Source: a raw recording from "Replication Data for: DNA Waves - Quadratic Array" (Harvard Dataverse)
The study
Cell-free polymer biophysics. The authors push solutions of purified, fluorescently stained DNA by pressure through a microfluidic channel holding a square array of fixed micropillars (pitch about 18 µm). DNA length, concentration, buffer and pressure vary between recordings. Nothing is alive or enzymatically active.

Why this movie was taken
It is one of several pressures recorded for phage lambda DNA (48.5 kbp), 400 ng/µL in 5x TE with beta-mercaptoethanol (inferred 3%). Here the nominal pressure is 150 mbar; when it was switched on or off is unknown. Widefield fluorescence, 10x, mid-array (inferred from the file name). Grey is DNA-bound dye (YOYO-1 per the paper); brightness roughly follows local DNA amount and illumination. The dark lattice is pillars; channel walls are also dark. Single molecules are not resolved. About 1.60 µm/pixel (inferred). 225 consecutive raw frames, 21.0 ms apart (19 ms exposure), 3.14 to 7.85 s into a 60 s recording. Flow direction is not recorded, and fluid can pass several pillars between frames. Contrast is fixed within this movie (gamma 0.8) but not comparable between movies. The excerpt was not chosen for its content and may be uneventful.

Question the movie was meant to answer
How is DNA fluorescence distributed across the pillar array at this pressure, and does that distribution change over time?

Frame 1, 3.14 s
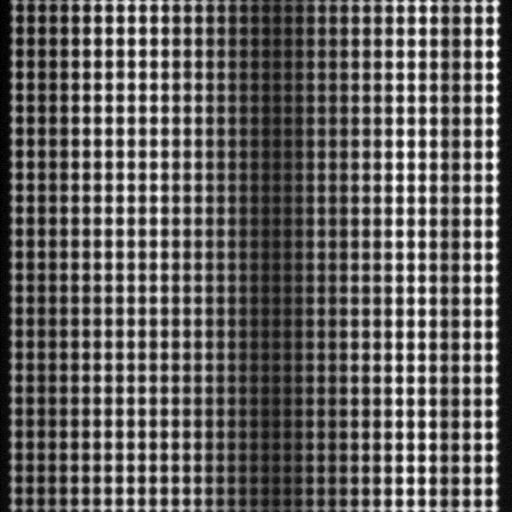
The system is a crowded solution of lambda DNA, coils roughly a micrometre across with contour lengths of about 16 µm, pushed between fixed pillars 18 µm apart. At 400 ng/µL the coils should overlap several-fold, so the solution is viscoelastic: flow through each gap stretches the molecules, which store tension and recoil if they have time between pillars. In other polymer solutions, this elastic stress can destabilise flow even without inertia and rearrange the polymer. The recording asks whether that happens at 150 mbar and how steady any pattern is. YOYO-1 reports local DNA amount, not stretching.

At this moment the DNA is unevenly shared across the channel but fairly uniform along it. A dim lane, about five pillar columns wide at its core with graded flanks, runs lengthwise near mid-channel, while fluid on both sides is brighter, most strongly toward one wall. Fainter lengthwise streaks suggest fluid threads that follow the pillar columns with little sideways mixing. The lane is probably DNA-poor, since a simple lamp profile would rarely be darkest mid-channel, though uneven illumination or staining could contribute. No oblique bands or discrete waves are evident. Because lambda coils diffuse so slowly, the lane could be maintained by flow or left from earlier; one frame cannot tell.

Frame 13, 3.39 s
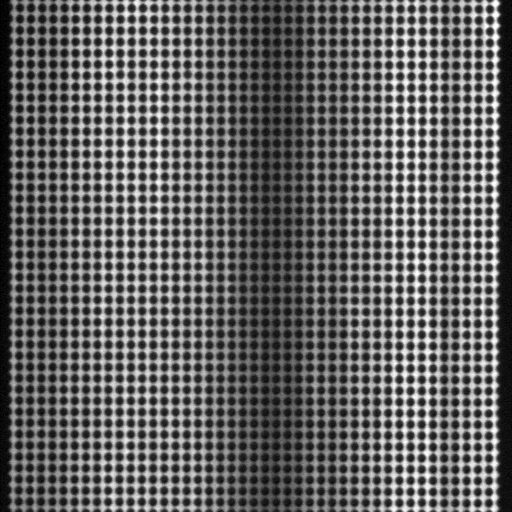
The DNA solution is flowing through the array, while its broad distribution holds. Faint DNA-richer and DNA-poorer patches, a few percent apart in brightness and about three or four pillars long, all travel the same way along the columns at roughly 0.3 mm/s, about a third of a pillar spacing per frame. The dim lane and the bright threads near one wall keep their places meanwhile.

Moving patches alone could be waves running through the fluid, but their common direction and similar speed across the channel suggest that DNA is simply being carried. At that speed the solution has advanced only about five pillars in this quarter second, so most of the DNA first seen is still in view. The lane's persistence is therefore not yet a test of what arrives from upstream. Diffusion would not blur it either: a lambda coil, at roughly 0.5 µm²/s or less, moves under a micrometre in this time. The steadiness does argue against strong sideways stirring, which would bend or break up the threads.

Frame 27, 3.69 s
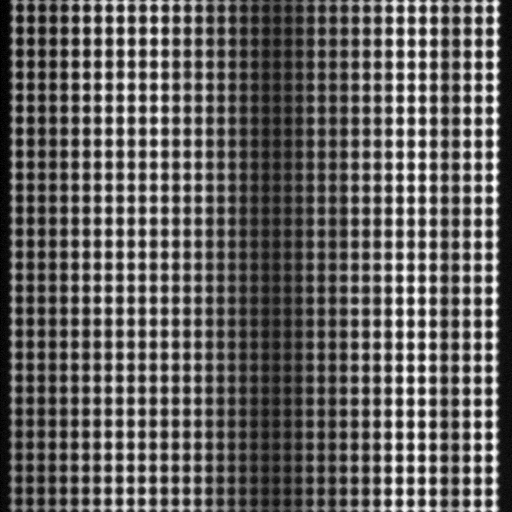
DNA keeps its lane and threads as the solution moves on, with patches still drifting downstream along the columns. The first change is slight: on the lane's sharper flank, the brightness step between neighbouring columns has grown from about 1.2-fold to nearly 1.3-fold at the upstream end, with little change farther down.

The record has lasted 0.55 s, which is short for these molecules. Work on the same kind of solution gives lambda DNA a relaxation time of 1.43 s (PMC10893274). Patches pass a pillar roughly every 55 ms, so a molecule meets some 25 pillars before it could relax. It probably stays partly stretched from post to post instead of recoiling between them, which is the condition for elastic stress to accumulate.

No such stress has visibly redistributed DNA across the lane. Either the flow is still below the threshold for large waves, or they need more time. Fluctuations in stretching could be present anyway, because YOYO-1 would miss them wherever DNA amount stayed even.

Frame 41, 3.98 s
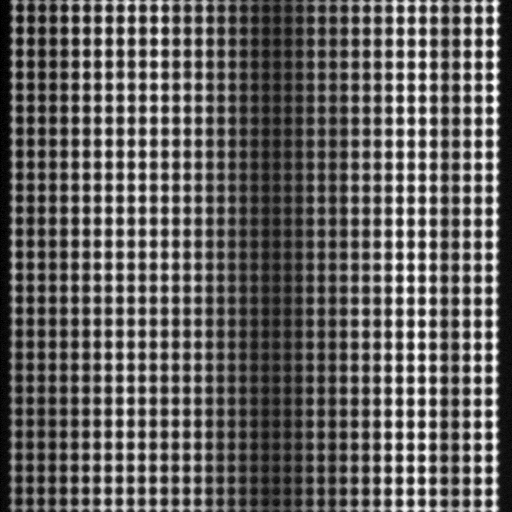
DNA holds its broad distribution while patches stream along the columns. The DNA-poor lane keeps its place, and the step on its sharper flank is growing from the upstream end, as though slightly different solution were arriving there.

The finest streaks say more than the broad lane. Near the brighter wall, a thread only a column or two wide is about a fifth dimmer than its neighbours and runs the length of the view. Lamp illumination is normally too smooth to make steps that narrow, so these streaks probably reflect real differences in stained DNA, even if lighting contributes to the broader gradient. At 0.5 µm²/s, single coils would need about five minutes to diffuse across one pillar spacing, whereas flow at about 0.3 mm/s carries them through the whole view in two to three seconds. Such threads could therefore have formed upstream and simply be carried through, with no process here sorting the DNA. Their persistence limits sideways mixing, but does not show where the unevenness arose.

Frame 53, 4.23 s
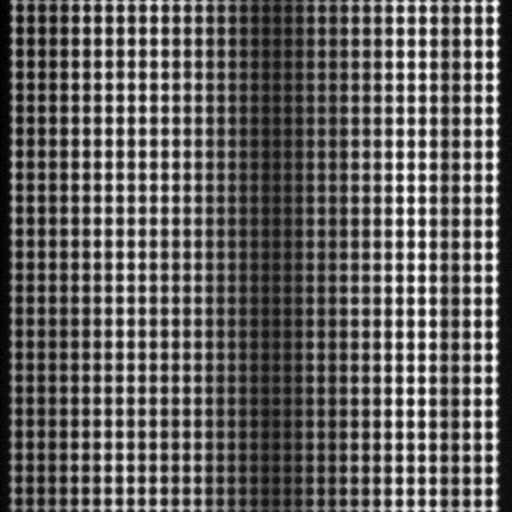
A compact dark spot has entered the view from upstream inside the DNA-poor lane and is moving down a single gap between pillar columns. It is about a third dimmer than the fluid around it, so it is probably a small particle or bubble that excludes DNA, though a DNA-free parcel is possible. It has already passed about nine rows, which shows directly that material is travelling along the columns. Around it the lane and threads keep their columns, and the DNA patches among them drift the same way.

No pillar gathers a lasting bright deposit. In DNA electrophoresis through post arrays, long molecules can hook around a post and hang there for a while. Here there is no sign of DNA sticking or entangling in large enough amounts to clog gaps and divert the flow. Brief hooking by individual coils could still be common, because this imaging would not resolve it. The lane therefore probably isn't a wake behind an obstruction in view, though one upstream remains possible.

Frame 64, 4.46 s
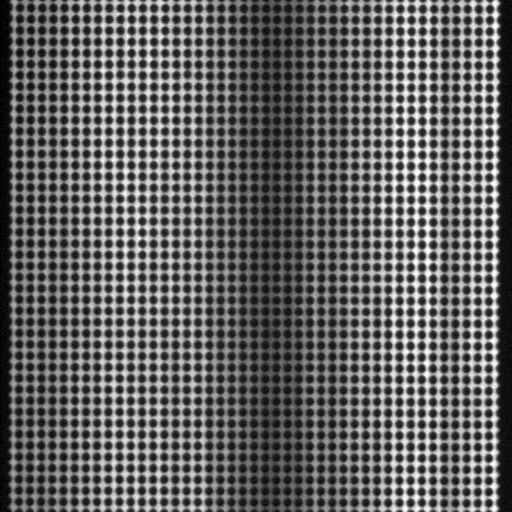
The lane's sharper flank is steepening. The brightness step there has grown from about 1.2-fold to nearly 1.3-fold since the start, and it is larger upstream than downstream, while the lane's core and the broad pattern hold. The dark spot continues down its gap in the core.

The core's constant depth helps test bleaching. If DNA there were nearly stagnant, its YOYO-1 would stay under the lamp longer and fade relative to faster fluid. The core has changed by only about 1%, and it plainly moves, so DNA there is being replaced within seconds. Bleaching of trapped DNA is therefore an unlikely cause of the lane.

If the lane really holds less DNA, its fluid should be less viscous and could flow faster under the same pressure. The faint patches in the core are not clearly faster than those outside, however. The dark spot is faster, but a solid object riding at mid-depth would outrun fluid slowed by floor and roof. A viscosity contrast therefore remains a guess.

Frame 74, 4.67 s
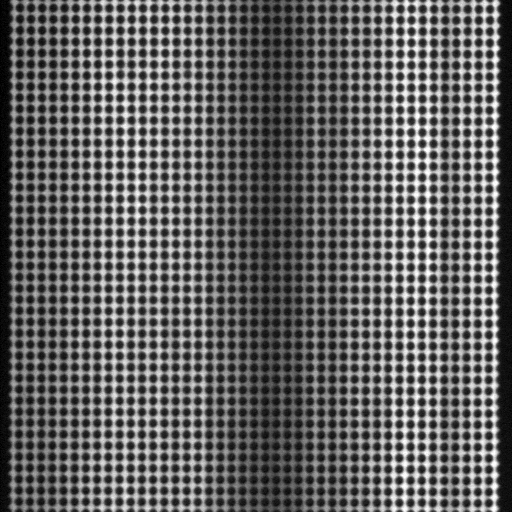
The dark spot, now midway along the view, shows how straight the fluid's path is. It has kept to the same gap in the DNA-poor lane, straying sideways by no more than about 3 µm while moving at about 0.55 mm/s. The DNA patches around it travel the same way at roughly 0.3-0.4 mm/s. The spot may ride near mid-depth, where flow is fastest, whereas the patches average over the channel's depth.

The lane agrees. It crosses all of the roughly 45 pillar rows in view, about 0.8 mm, shifting sideways by only a fifth of a column and becoming no wider downstream. In a square array with flow along its rows, steady streamlines part around each post and rejoin in the same column, so posts alone need cause little mixing. Strong elastic fluctuations would probably throw DNA into neighbouring columns and soften the lane downstream, which isn't seen. Weak fluctuations, or ones that cancel over each pillar spacing, remain possible.

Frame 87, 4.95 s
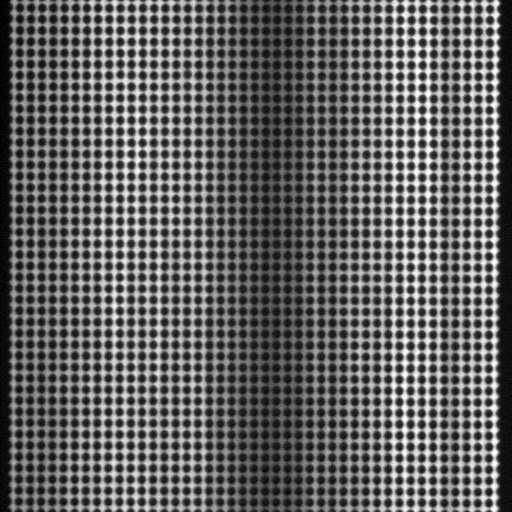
The DNA-poor lane has two unlike flanks, and the sharper one is still changing. Toward the brighter wall, DNA rises gradually over many columns. On the opposite side, it steps up within about two columns, by roughly 1.3-fold at the upstream end but less at the downstream end. That step has been growing since the start, upstream first.

This order points to supply. If local flow were sorting DNA at the flank, the step should build along its whole length together or become stronger the longer fluid has spent among the posts, that is, downstream. A change that begins upstream and spreads with the current is more simply a slightly different stream entering the view.

Symmetric sideways spreading from the lane should also soften both edges alike, so the unequal flanks were probably inherited from upstream or from an earlier flow state. Patches of DNA continue to drift down the threads, and the dark spot in the lane's core has passed about two-thirds of the view.

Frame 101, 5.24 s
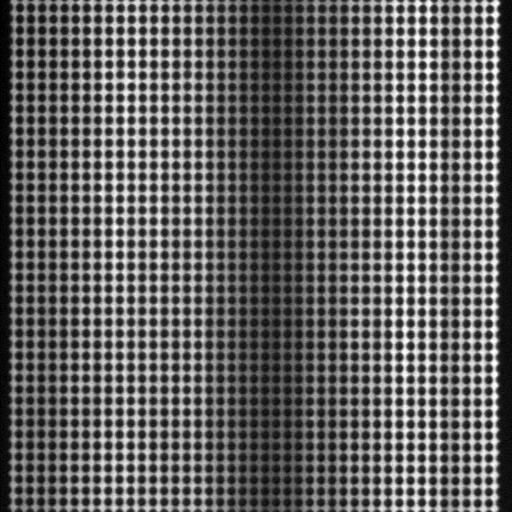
DNA patches among the threads can be followed downstream, and they show how the solution deforms as it travels. A patch stays recognisable for roughly half a second, in which it passes about ten pillars, before it has largely changed shape. The channel in this kind of device is only about 11 µm deep (PMC10893274), so DNA near mid-depth outruns DNA near the floor and roof, and each post slows the fluid beside it. Such shear would draw a compact DNA-richer parcel into a lengthwise streak without moving it to another column.

The threads themselves run nearly straight. The brightest column on the sharper-flank side differs between stretches as patches pass, but there is no fixed slant, so fluid does not seem to drift sideways past the posts. The lane keeps its place, and its sharper flank now shows a step of about 1.3-fold along most of the view, as the steeper stretch moves downstream. Changing sideways excursions from strong elastic fluctuations are not apparent.

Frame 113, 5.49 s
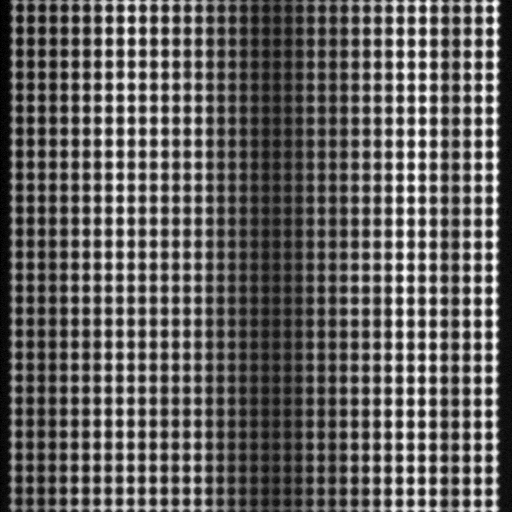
The dark spot has left the downstream end, after crossing about 0.8 mm of array in roughly 1.4 s without changing columns. DNA patches keep drifting the same way, and the DNA-poor lane and its neighbouring threads hold their places. The step on the sharper flank is now about 1.3-fold over the whole length in view.

The gap against the brighter wall gives another clue. DNA there stays as bright as in the strongest threads, while a dimmer thread lies a few columns inward. In dilute flowing solutions, stretched DNA tends to migrate away from walls, leaving a depleted layer a few micrometres thick. No such loss is visible here, perhaps because overlapping coils screen the hydrodynamic interactions that drive migration, though a layer that thin could be missed at this resolution. Wall depletion therefore looks unlikely to explain the broad pattern, whose main deficit is mid-channel. The space beside the last pillar column may be more open and so look brighter, but the opposite wall lacks an equally bright edge, so uneven DNA supply or lighting probably contributes.

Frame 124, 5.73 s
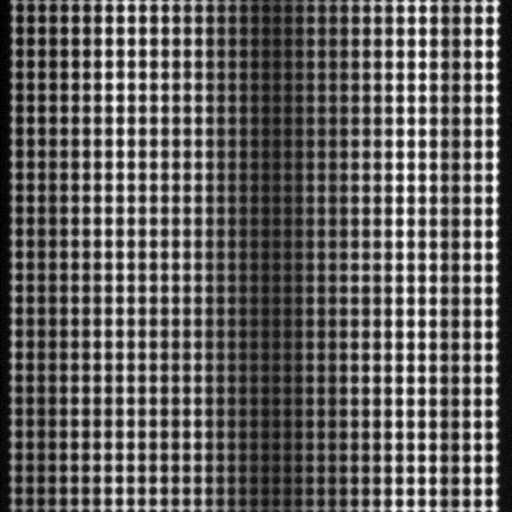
The solution supplies a slightly different DNA profile than it did at the start. The lane's sharper flank now steps by about 1.3-fold evenly along the view, against about 1.2-fold at first, because DNA brightness fell inside the step and rose a little outside it. The threads near the brighter wall have changed by only a few percent.

This bears on whether flow is sorting the DNA here. In some other semidilute polymer solutions, flow amplifies small concentration differences, because stress in the stretched, overlapping chains can drive polymer toward already crowded regions faster than diffusion evens them out. The sharper step looks at first like such amplification. But it appeared upstream first and reached the downstream end about 1.8 s later, a speed near 0.4 mm/s and close to that of the DNA patches. It was therefore probably carried in, and the contrast between the threads near the brighter wall shows no matching growth. Sorting may still occur upstream, or have reached a steady state before this view.

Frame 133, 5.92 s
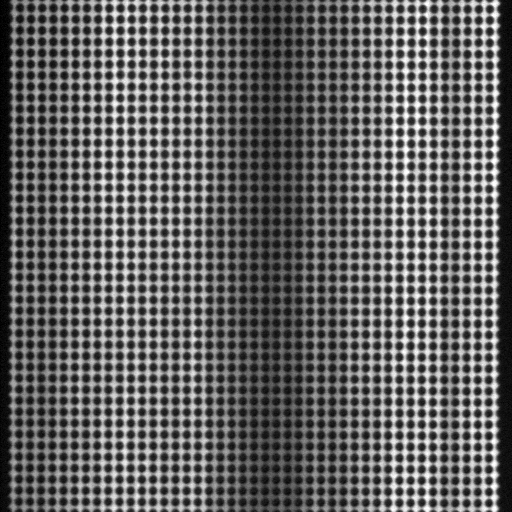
DNA continues to stream along the columns, and the DNA-poor lane keeps its place with its sharper flank still slightly steeper than before. No oblique or lateral band crosses the view.

Because the flow is this slow, the absence of waves is meaningful. Each image sums 19 ms, in which fluid at about 0.3 mm/s moves some 6 µm, a third of a pillar spacing. DNA-rich bands a few pillars long that travelled with the fluid would therefore stay sharp, as the faint patches do, and could be followed from frame to frame. Only oscillations faster than the frame rate, or structures finer than a gap, would be averaged away.

Sideways structure is equally well recorded: a thread wandering by a column or more would look wider or shift between frames. Individual threads brighten or dim by a few percent as patches pass, but their columns hold. The average paths of the DNA are thus steady, even if stretching and recoil at individual pillars fluctuate unseen.

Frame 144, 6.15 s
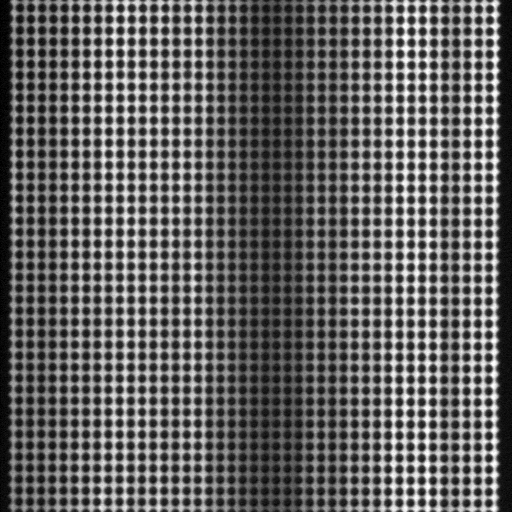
DNA enters and leaves the array in balance: total brightness has stayed within about 1% while solution has streamed through for about 3 s, long enough for much of the DNA first in view to be replaced. The lane's core is equally steady. Its inner edge on the sharper-flank side is not, having dimmed by about 5%, so the DNA-poor region has spread outward there by a fraction of a column.

The steady total also limits bleaching. A molecule is in view for roughly two to three seconds, so little of its dye can be lost before it leaves. Beta-mercaptoethanol probably helps too: it is added to YOYO-1-stained DNA as an oxygen scavenger to suppress photonicking, the cutting of DNA by light on the dye (PMC3799460). Such cuts would shorten the molecules and weaken the solution's elasticity without changing brightness, so a steady amount of DNA doesn't prove that molecule length is unchanged.

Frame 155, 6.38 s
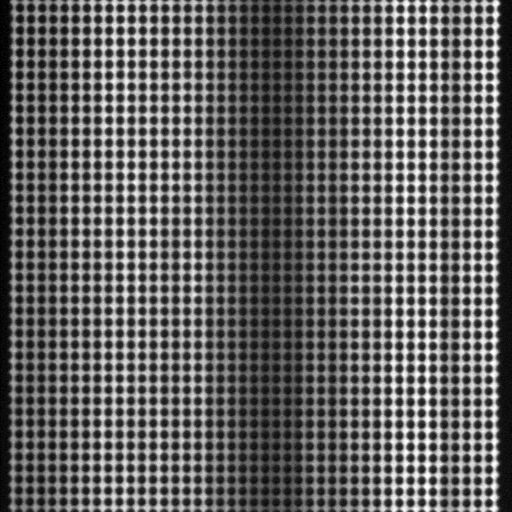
The sheltered spaces between successive pillars in a column hold about a fifth less fluorescence than the open gaps beside the pillars. In square arrays carrying this kind of solution, dark regions of low DNA concentration form in exactly those spaces, where vortices gather DNA and shed it in cycles, and stagnation there is thought to precede the larger waves (PMC10893274). A mild, steady depletion of the sheltered spaces would fit an early stage of that behaviour, though the gap shape and out-of-focus light could also contribute.

Shedding itself is not apparent. No row or oblique band of these spaces fills or empties together; their brightness varies from space to space without coordination, as drifting DNA patches pass. Small steady vortices could still exist, because fluid circulating with a fixed DNA content would look no different.

The DNA-poor lane keeps its place, its sharper flank now stepping by about a third, and the bright threads stay in their columns.

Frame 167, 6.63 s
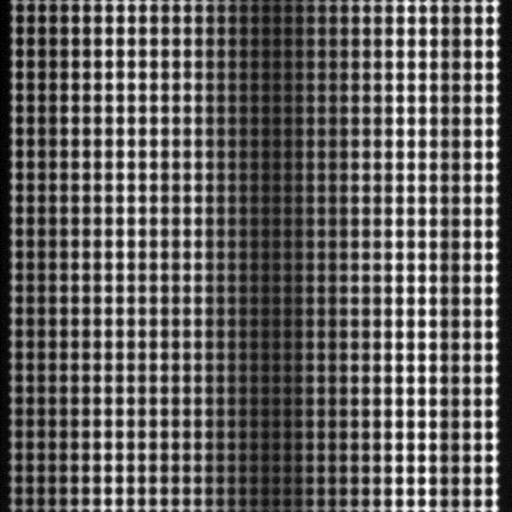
The step on the lane's sharper flank persists and has steepened a little more, to about 1.35-fold, while the lane and threads keep their columns and DNA patches drift downstream.

Steepening is the opposite of what diffusion would do. Differences in DNA concentration relax by cooperative diffusion, in which crowded chains push apart osmotically. Crowding generally speeds this up, even though overlap slows the wandering of a single coil. At this concentration it is perhaps a few µm²/s, so smoothing a thread across one pillar spacing should take roughly a minute. Fluid crosses the view in two to three seconds, in which DNA would spread only a few micrometres, too little to erase the threads.

The pattern in view is therefore set mainly by what arrives, and it changes when the arriving stream changes. No active sorting is needed, and fluctuations strong enough to mix neighbouring columns remain unsupported.

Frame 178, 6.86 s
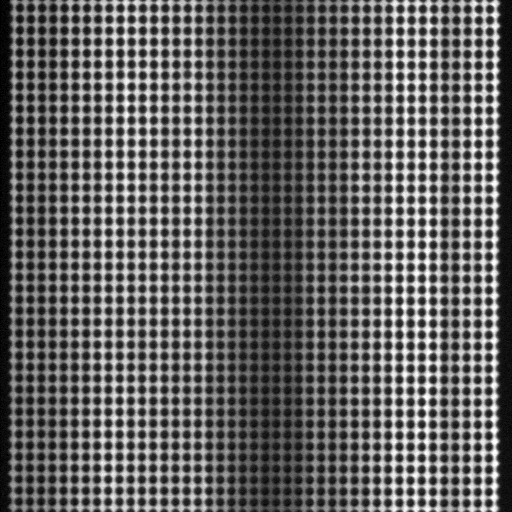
DNA patches keep travelling along the threads while the lane holds its place, and the steepest part of its sharper flank now lies in the downstream half of the view, as expected if that stretch was carried in earlier.

Both the lane and the patches could reflect dye per molecule rather than DNA amount. YOYO-1 stains lambda DNA very unevenly at low dye loading, and equilibration between molecules is extremely slow, though high ionic strength speeds it up (PMC3799460). A comparable preparation used one dye per 50 base pairs (PMC10893274), so imperfect mixing of such a viscous solution could leave poorly and well-stained portions that flow then draws into threads. With equal DNA concentration there would be no osmotic push between lanes. Only the slower wandering of whole coils, hindered by overlap, would blur them, and the lane would not be less viscous. Brightness alone cannot separate these cases, but either way the threads give no sign of strong mixing between columns.

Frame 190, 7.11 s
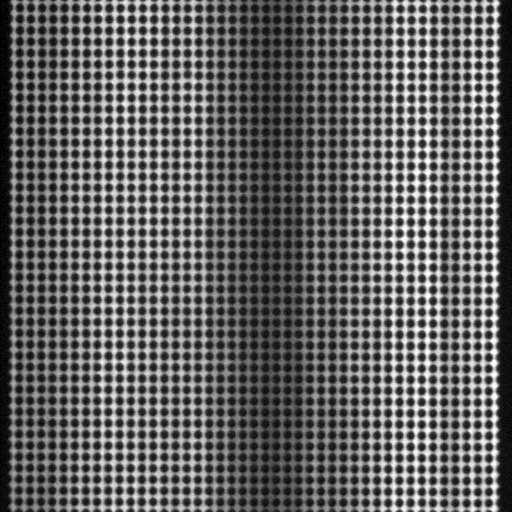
The boundary at the lane's sharper flank stays smooth as DNA flows along it. Its position differs by no more than about half a column from one stretch to another, with no growing undulation, even though the step across it has risen to nearly 1.4-fold downstream. Patches continue to pass along the threads on both sides.

This is a test of stability. If DNA amount really steps up there, viscosity and elasticity should step up too, and in other flows, side-by-side polymer streams with different elasticity can become unstable at their boundary, which then ripples. A ripple that grew downstream should be clearest at the end where fluid has travelled farthest, and none appears there. The pillars may help by resisting sideways flow, or the contrast in elasticity may be too weak, especially if the lane partly reflects uneven staining. Ripples much smaller than a column could be missed.

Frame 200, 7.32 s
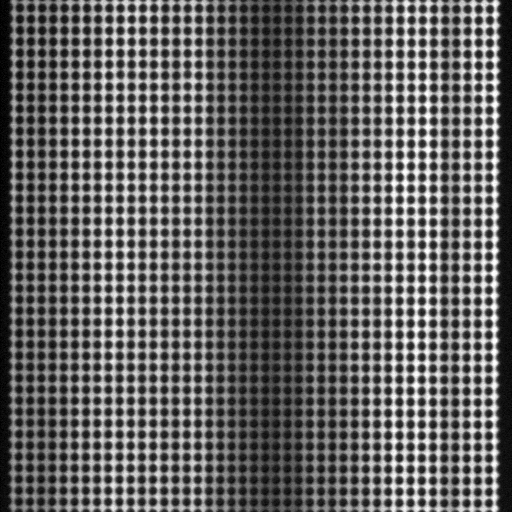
The solution is in sustained flow, neither starting nor stopping: DNA patches have travelled at about 0.30-0.34 mm/s, typical of the columns together, throughout the record. The lane and threads keep their columns, and the sharper flank holds its steeper step.

Because the pressure's switching time is unknown, this steadiness helps limit which stage of flow we are watching. When flow starts in a viscoelastic solution, the molecules need several relaxation times to stretch and build stress, and both speed and paths around pillars can shift as they do. No lasting speed-up, slow-down or sideways shift is seen over about three relaxation times of 1.43 s (PMC10893274), so any such adjustment was probably over before the excerpt began. Resting solution left after pressure was removed is excluded by the moving DNA. The slow change at the lane's flank then reflects a small change in what the flow brings, not in the flow itself.

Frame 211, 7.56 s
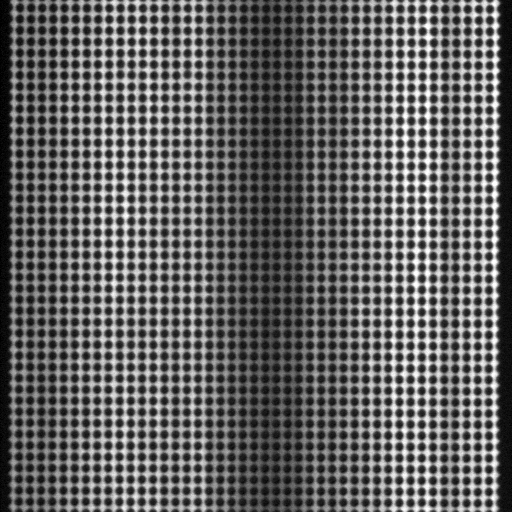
DNA keeps streaming through its columns, and the lane, unequal flanks and bright threads remain. Individual threads have changed by a few percent since the start: on the sharper-flank side, one nearer the bright maximum has lost about 6% and one just outside the step has gained about 5%, without moving to another column.

How much this rules out depends on how slowly the chains relax. For this DNA length, concentration and buffer, related work gives about four times the overlap concentration and a relaxation time of 1.43 s (PMC10893274). The 4.4 s record therefore covers about three relaxation times, and the fluid has crossed the view almost twice. A molecule passes a pillar some 25 times faster than it relaxes, so elasticity should matter strongly, yet DNA is not visibly thrown between columns. Fast rearrangement is argued against; slower waves, or drift over tens of seconds, are not.

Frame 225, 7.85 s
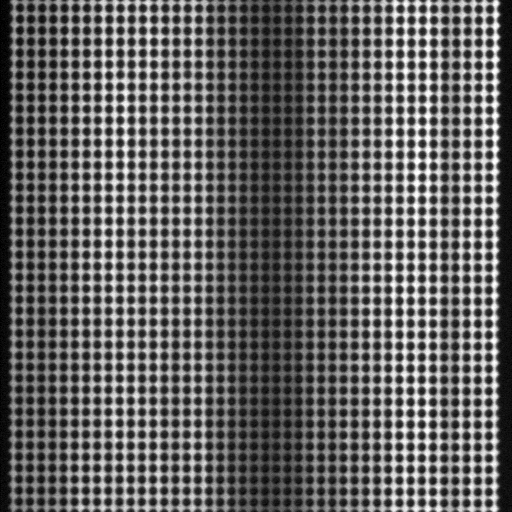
Flow keeps refreshing the DNA while each column nearly keeps its share. Over the whole 4.7 s the DNA-poor lane and bright threads stayed in place, although about two view-lengths of solution passed through, so the incoming fluid must carry much the same uneven profile. The one slow change is at the lane's sharper flank, where the step has grown from about 1.2-fold to about 1.35-fold and the dim region has widened by under a column.

The patches within the threads are real and informative. They extend over several pillars, last from frame to frame and move one way, which camera noise would not do. In resting solution, DNA spreads well under a micrometre in tens of milliseconds, so they must be carried by flow or run through it as weak waves. Slightly uneven DNA or staining, stretched out by shear, is the simpler explanation.

Elastic fluctuations may occur unseen, but none visibly reorganises DNA into large waves or mixes the lanes.

